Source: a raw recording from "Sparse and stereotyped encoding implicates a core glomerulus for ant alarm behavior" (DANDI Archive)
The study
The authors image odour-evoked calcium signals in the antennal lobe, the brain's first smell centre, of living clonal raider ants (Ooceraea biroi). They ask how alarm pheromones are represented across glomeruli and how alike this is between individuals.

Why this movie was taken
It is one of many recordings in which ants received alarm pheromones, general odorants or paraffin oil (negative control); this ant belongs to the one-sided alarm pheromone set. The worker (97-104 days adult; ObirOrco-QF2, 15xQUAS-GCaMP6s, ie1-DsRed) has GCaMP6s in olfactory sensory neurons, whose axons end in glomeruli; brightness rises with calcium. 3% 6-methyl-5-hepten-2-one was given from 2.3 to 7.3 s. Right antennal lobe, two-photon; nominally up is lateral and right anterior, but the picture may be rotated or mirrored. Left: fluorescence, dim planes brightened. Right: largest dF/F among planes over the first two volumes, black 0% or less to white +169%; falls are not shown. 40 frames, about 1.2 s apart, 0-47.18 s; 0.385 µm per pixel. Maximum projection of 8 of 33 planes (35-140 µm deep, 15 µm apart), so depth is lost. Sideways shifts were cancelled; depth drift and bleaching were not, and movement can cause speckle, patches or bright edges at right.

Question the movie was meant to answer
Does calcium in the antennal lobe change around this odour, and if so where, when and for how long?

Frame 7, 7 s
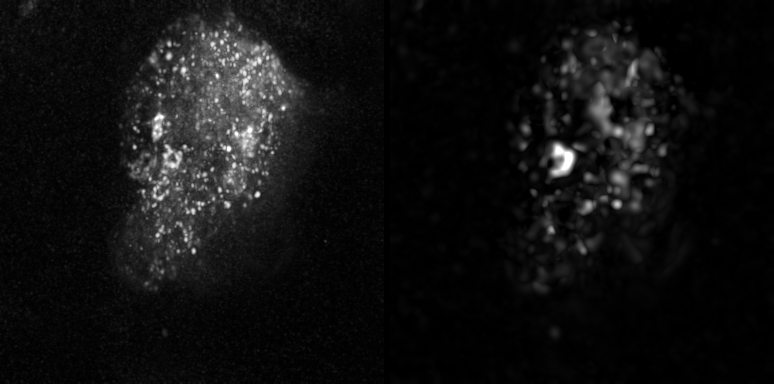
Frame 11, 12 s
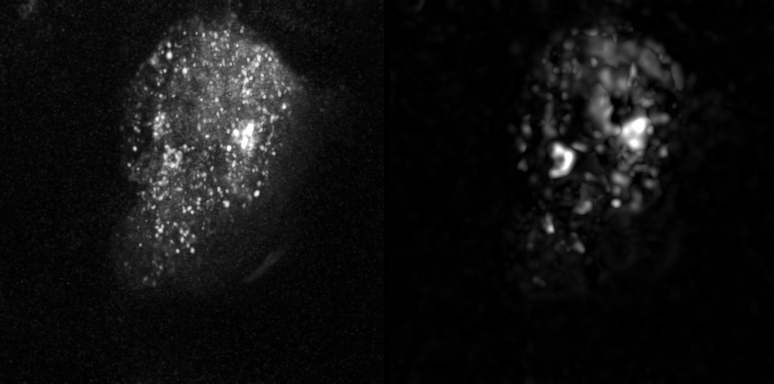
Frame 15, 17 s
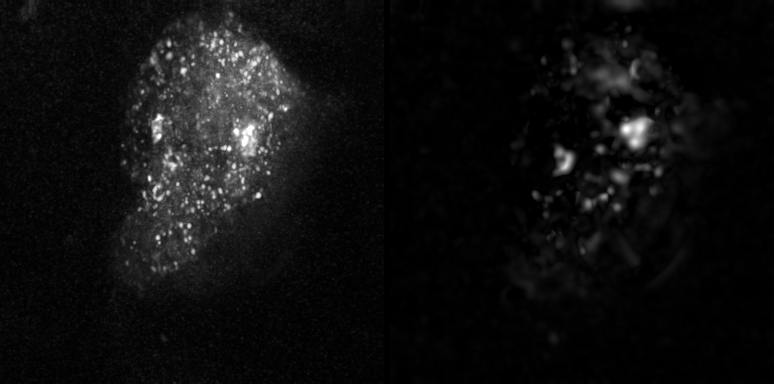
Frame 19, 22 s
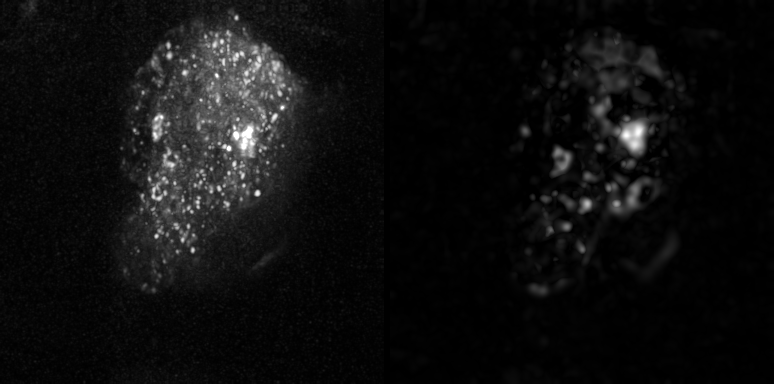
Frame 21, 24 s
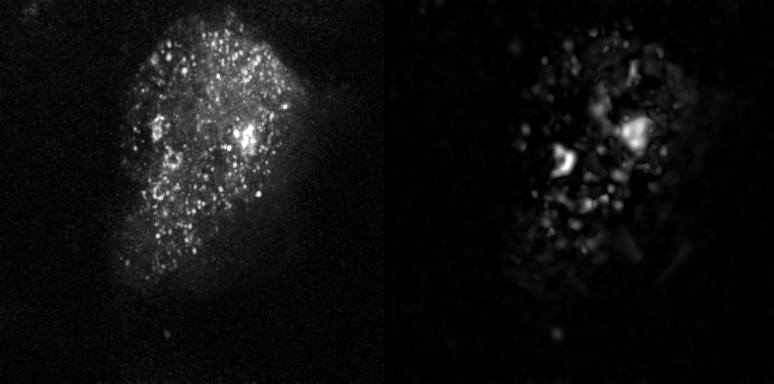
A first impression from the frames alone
One glomerulus gains calcium late and holds it for about 40 s after a 5 s ketone pulse. Frames: the patch is first apparent near 5 s, reaches about +60% at 7 s and about +140% at 12 s, holds near +125% to about 25 s, stands almost alone at 30 s, and still reads about +50% at 47 s. It survives volumes in which the ring, the branch and most scattered rises drop out together. Established: GCaMP6s unbinds calcium within seconds, so the indicator alone does not explain tens of seconds. Inference: these sensory terminals may keep firing, may clear calcium slowly, or the ketone may linger at the antenna. The notes report the same site brightening slowly in another trial with the same ketone and staying near baseline for 4-methyl-3-hexanol until late movement, so the slow course may belong to this odour-glomerulus pair. A sustained alarm input could outlast the cue itself, but that is a guess.

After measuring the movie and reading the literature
One smell centre brightens long after odour ends
In living ants, one spot in the brain's first smell centre brightened slowly after a 5-second puff of an alarm-scent ketone and stayed bright to the end of the recording in all four trials checked (probably two ants), but whether the nerve endings or leftover odour cause this is untested.

Two tests that matter most could not be run: no paraffin-oil movie was offered, and the clips cannot be registered in depth. Odour at the antenna was not measured either, so the cause of the long response is untested.

What is seen is a slow, lasting rise in one glomerulus. In plain fluorescence, divided by a surrounding annulus to remove bleaching, it climbs from baseline at frame 5 to 1.2-fold at 7.3 s and 1.8-fold near 16 s, and is 1.39-fold at 47 s. None of 412 other lobe positions had a larger mean over frames 10-30. The undivided signal is smaller and ends near 1.15. The brightening reported at 5 s is a step in the dF/F panel that the surroundings share. Some of the lateness is probably delivery delay: hexanol-driven glomeruli in this ant start at 6-8.5 s.

The rise repeats in 4 of 4 ketone trials, two from this ant and two from what looks like one other ant (image correlation 0.97). The weakest, +0.36, only just exceeds its null maximum of 0.31. That the ants share the glomerulus is inferred from position and resting brightness.

Could the processing produce it? The movie is a maximum over 8 of 33 planes without depth correction, and similarity to the first image falls as the site brightens in all four trials. But in three of the four, late frames that match early similarity still show 1.28- to 1.51-fold brightness, and median brightness rises too. Drift alone is unlikely, though it may alter the size.

Neither alcohol trial shows the rise. With 4-methyl-3-hexanol in the same ant the site falls from frame 6 to about 0.72, which the dF/F panel hides. I first took this, with a fall after 4-methyl-3-heptanol in another ant, as an opposite response. The checks narrow that. A different spot dims in 5 of 5 trials of both odour classes, and the heptanol fall is not distinctive at the start (15 of 458 positions more extreme) and follows drift; the hexanol fall stands out (1 of 425) but is one trial.

Three hexanol-driven glomeruli decay to half by 18-24 s, so the indicator alone does not explain the hold. Slow receptor or terminal calcium and lingering ketone both remain; I found no fast ketone glomerulus to separate them.

The source paper could not be read and probably plots this odour. The nearest opened paper, from the same laboratory, reports a slower decline to 3-hexanone in one glomerulus of old ants. Prolonged axonal responses are known in flies. This is a new case of a known kind.

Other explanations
1. Lingering ketone as sole cause, about 33%. For: all 4 ketone trials are long and no concentration was measured. Against: weak only; the two ants differ (partial decline in the first, none in the other).
2. Depth drift or movement, about 8%. For: depth is not registered and image similarity falls as the site rises in 4 of 4 ketone trials (r -0.41 to -0.72). Against: where late frames match early similarity (3 of 4 ketone trials; none matched in 16004970) the rise is 1.49, 1.51 and 1.28 against 0.98-1.01; a step of 0.32-0.53 remains after similarity regressors; the same sub-blobs light in both trials of this ant.
3. Indicator kinetics, about 3%: hexanol-driven glomeruli decay faster.
4. Spontaneous fluctuation or carry-over from earlier trials, about 5%: trial order is unknown; the start follows the valve in 4 of 4.
5. For the fall with hexanol: receptor inhibition, lateral presynaptic inhibition, carry-over, bleaching or drift. A different spot dims by about 20-60% in 5 of 5 trials of both odour classes, so a slow fall by itself is not odour-specific. The hexanol fall is sharper at the start (step 1 of 425 discs more extreme) and persists at similarity-matched frames (0.74 against 1.0), but it is one trial. The heptanol fall is not distinctive at the start (15 of 458 more extreme) and follows drift (r +0.69).

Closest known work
Nearest: PMC11265976 (opened). Same: species, line, laboratory, alarm-responsive glomeruli with time series; the 3-hexanone response in PGb declines more slowly in old ants; a very small negative deflection to propionic acid in G2/G3. Differs: odours at 48%, and no tens-of-seconds hold to this ketone in the passages read. Left as new, if the source paper lacks it: the >35 s hold to this ketone.
PMC5960692 (opened): 'prolonged' and negative calcium responses in fly sensory axons; 10 s pulses, 20 s recording, most positive responses back to baseline.
PMC5676773 (opened): one fly sensory neuron class excited by one odour and inhibited by another through a constitutively active receptor; different species and method.
PMC3499765 (opened): timing depends on receptor, inhibitory responses last longer; much shorter scale.
PMC6581506 (opened): axon calcium sustained during long odour, not shown after it.
PMC13733831 (opened, about 2,000 characters only): spontaneous activity in developing ant sensory neurons.
PMC9941220 (opened): alarm behaviour; no antennal-lobe passage found.
Lead from memory, ultra-prolonged activation of mosquito CO2 neurons: searched, not found.

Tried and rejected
Brightening at 2-5 s: a step in dF/F shared with the annulus. The ring hotspot jumps between 0 and 150% from volume to volume. A fast-decaying ketone glomerulus as a control for lingering odour: candidates were brief or noisy. The +295% patch in 16002660 at frames 27-29: movement, from its timing with the drop in image similarity. A general two-way claim for ketone and alcohols: narrowed, because another spot dims in 5 of 5 trials whatever the odour and the heptanol fall is not distinctive. Identity of the glomerulus between ants rests only on position and brightness; image correlation is 0.72-0.75.

